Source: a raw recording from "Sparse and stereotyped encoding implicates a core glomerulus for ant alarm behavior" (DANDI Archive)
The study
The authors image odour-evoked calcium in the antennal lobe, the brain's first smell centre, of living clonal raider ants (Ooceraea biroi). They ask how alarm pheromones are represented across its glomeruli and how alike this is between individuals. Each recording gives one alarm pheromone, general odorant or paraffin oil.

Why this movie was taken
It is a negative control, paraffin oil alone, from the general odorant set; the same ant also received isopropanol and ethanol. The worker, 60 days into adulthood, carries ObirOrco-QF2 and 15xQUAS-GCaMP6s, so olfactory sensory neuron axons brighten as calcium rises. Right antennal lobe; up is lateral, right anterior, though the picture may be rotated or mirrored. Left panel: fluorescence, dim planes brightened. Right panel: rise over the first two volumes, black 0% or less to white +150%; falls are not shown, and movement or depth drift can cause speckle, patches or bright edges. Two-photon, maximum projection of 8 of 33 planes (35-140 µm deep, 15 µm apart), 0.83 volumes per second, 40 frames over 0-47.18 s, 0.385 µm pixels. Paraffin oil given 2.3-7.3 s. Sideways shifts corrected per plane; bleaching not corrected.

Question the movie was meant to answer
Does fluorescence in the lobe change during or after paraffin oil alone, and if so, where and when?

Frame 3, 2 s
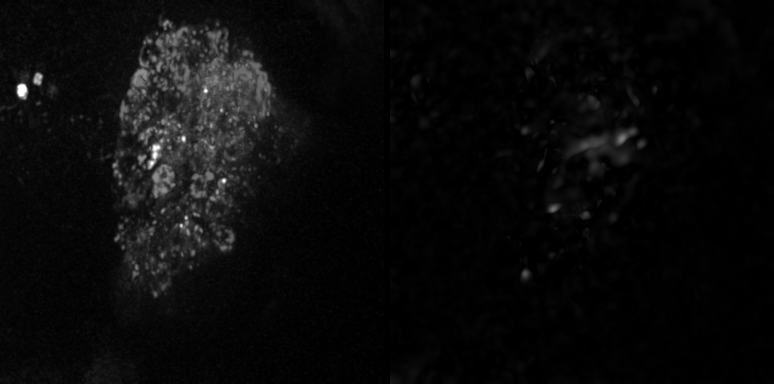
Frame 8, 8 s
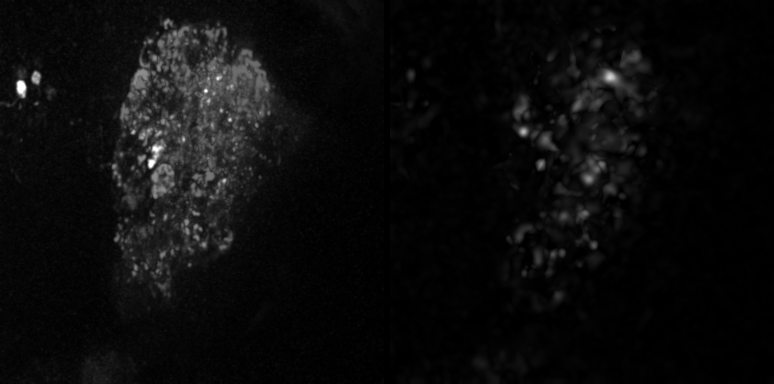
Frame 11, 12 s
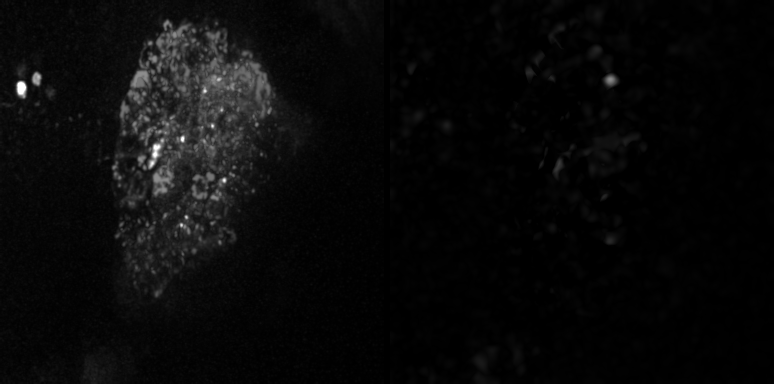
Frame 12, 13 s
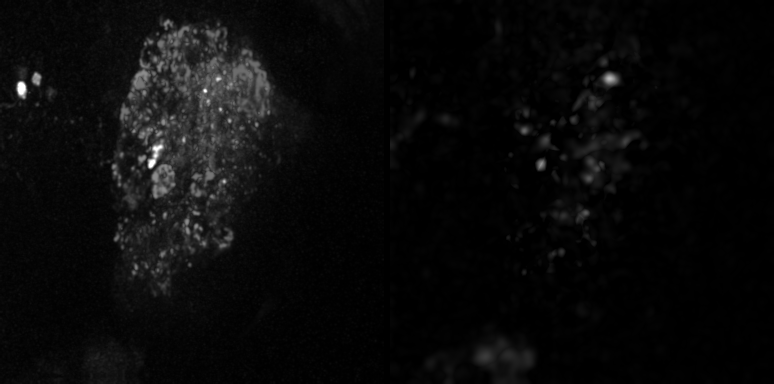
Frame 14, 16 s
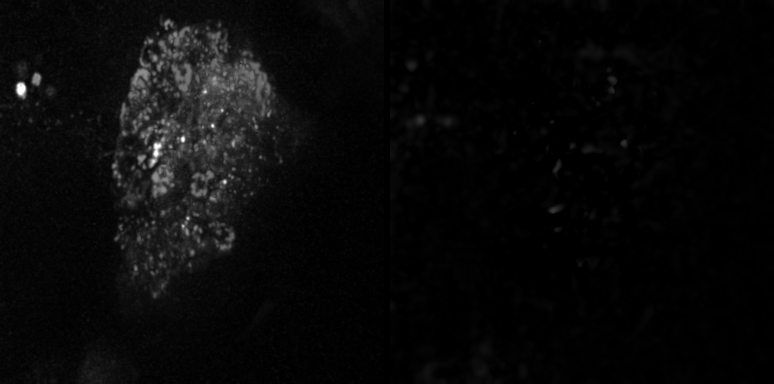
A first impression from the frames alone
A slanting band rises repeatedly in one place and is not explained by the overall position of the lobe. Seen: the band rises during delivery and returns near 17, 22, 25 and 45-46 s with much the same slant. Terminals look alike at 7 and 17 s, and at 42 and 45 s, yet only the second of each pair shows the band. Established: spontaneous spikes in receptor neurons can load their axons with calcium. Inference: a group of axons may fire in spontaneous bursts; a shift confined to one plane, or to part of the scan, remains a strong alternative. If neural, it would be a recurrent input event present in the solvent control, which could be mistaken for an odour response in other trials.

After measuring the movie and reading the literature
A recurring bright band, probably local tissue movement
In one recording from one ant given only solvent, the same thin slanted strip of its smell centre brightened and faded in five episodes; the position of the rest of the visible lobe predicts it poorly, but an unseen movement of one deep layer could cause it, so it cannot be called nerve activity.

What is untested comes first. The cause needs the raw plane holding the band, or a calcium-independent channel. Neither was supplied, so neither motion nor firing is shown.

What is seen: a thin slanted strip in the centre of the lobe brightens in five episodes, covering 10 of 40 volumes, in one of three movies of one ant: frames 3-6, single volumes 15, 19 and 22, and frames 38-40. Nine of those ten frames match one shape template at 0.80-0.97; frame 40 does not, and no other frame exceeds 0.68. Slant lies between 9 and 15 degrees in seven of ten frames, and the last episode sits somewhat to the left.

The reader's claim that overall lobe position does not explain the band is partly supported. A prediction from the rest of the left panel recovers 11 of 11 other in-lobe flicker sites in this movie at r = 0.68-0.95, but the two band parts only at 0.40 and 0.28. Frames 7 and 36 resemble 15 and 38 in pose yet lack the band. Against this, the closest-posed frame is itself a band frame for two of five tested, 5 and 15, and a few sites in the ant's other movies are also poorly predicted.

The projection could have made the band. The left panel favours bright terminals, and the band leaves no measurable rise there. The right panel takes the largest dF/F among 8 of 33 planes and hides falls. One dim plane shifting for part of a 1.2 s volume would suffice (inference). This ant's movies contain 183, 290 and 124 one-volume flicker peaks, against 15, 114 and 3 in other ants, one of which overlaps. A crisp arc in its isopropanol movie also recurs in one place and follows lobe pose (r = 0.84). The band is absent from 2 of 2 other movies of this ant, though depth may differ.

The first episode nearly fills the delivery window, and some ethanol sites also rise at frame 3, so a stimulus-linked event cannot be dismissed for that episode. Four of five episodes have no delivery.

I put local or deep-plane displacement at about 62%, axon bursts at 26% and a stimulus-linked response at 10%. The source paper could not be read. The nearest opened paper from the same rig mentions excluding trials for motion, and spontaneous receptor-neuron activity in ants is reported during development. What remains new is only the description of this band.

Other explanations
1. Spontaneous or state-linked bursts in a bundle of receptor axons, about 26%. For: focal, similar place and axis, parts co-varying, weakly tied to visible pose. Against: 0 of 2 same-ant repeats, no rise in the left panel, fast falls (core 44 to 3 and 49 to 3 in one volume). The falls are not decisive because the dilated baseline and zero floor clip small rises.
2. Response to paraffin oil, air switching or an antennal touch, about 10%, for episode 1 only. For: it spans frames 3-6 (2.4-6 s) and is gone at 7.3 s, nearly the delivery window; 3 of 6 listed ethanol sites in the same ant also rise at frame 3 (48-87), and all 6 listed sites of another ant's paraffin movie rise at frame 3. Those sites may also be motion: in that paraffin movie all 6 fall sharply together at frame 9 and return. Against: 4 of 5 episodes come with no delivery; 5 of 6 listed isopropanol sites rise only at frames 5-8.
3. Scan-line or registration strip, about 2%. A strip at random scan times should not return to the same slanted rows.
4. Bleaching, slow drift or saturation cannot produce one-volume reversals. Drift is real late (correlation with baseline 0.68-0.75 in frames 35, 37, 39 and 40) and may contribute to the last episode.

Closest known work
Nearest opened for the artefact reading: PMC11265976 (passages read), same line, lab and rig, with motion artefacts recognised and trials excluded. It does not describe a recurring band. PMC7318612 (one passage read): z-motion in two-photon imaging and its correction with a second marker channel, in mouse cortex.
Nearest for the neural reading: PMC13733831 (opened, abstract only), spontaneous calcium events in developing ant olfactory sensory neurons, synchronous in both antennae before eclosion. Same cell class; differs in age (pupa, not a 60-day adult) and in not describing a strip of the lobe.
PMC8691435 (passages read): clean air evokes stereotyped honeybee antennal-lobe patterns; stimulus-locked and glomerular.
PMC2841603 (passages read): ant projection neurons; mentions spontaneous co-activity in bees after odour.
PMC10060165 (passages read): no usable GCaMP6s decay value.
Left as new: only the description of this band in one recording. If neural, spontaneous adult axon bursts in an ant would be new among the papers opened; that is not shown.

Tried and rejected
- Sideways movement: measured left-panel shifts are at most 0.4 px, but planes were already shift-corrected and a dim plane would not be seen.
- Whole-lobe pose as the sole cause: disfavoured by prediction, not excluded.
- Coupling to the hazy patch outside the lobe: r = 0.15, p = 0.18; another patch nearby gives r = 0.31, p = 0.03, uncorrected for five sites tested.
- Finding the band in the left panel: nothing there.
- Decay speed to exclude calcium: dropped, since the display clips small rises.
- Left-panel difference maps between episodes: mixed. Frames 19 and 22 agree at 0.53 and frames 3-6 and 15 at 0.31, but 3-6 and 19 give -0.46; frame 11 resembles 22 at 0.74 with no band.
- Onset before odour arrival as an argument against a stimulus response: withdrawn, because ethanol sites also rise at frame 3.

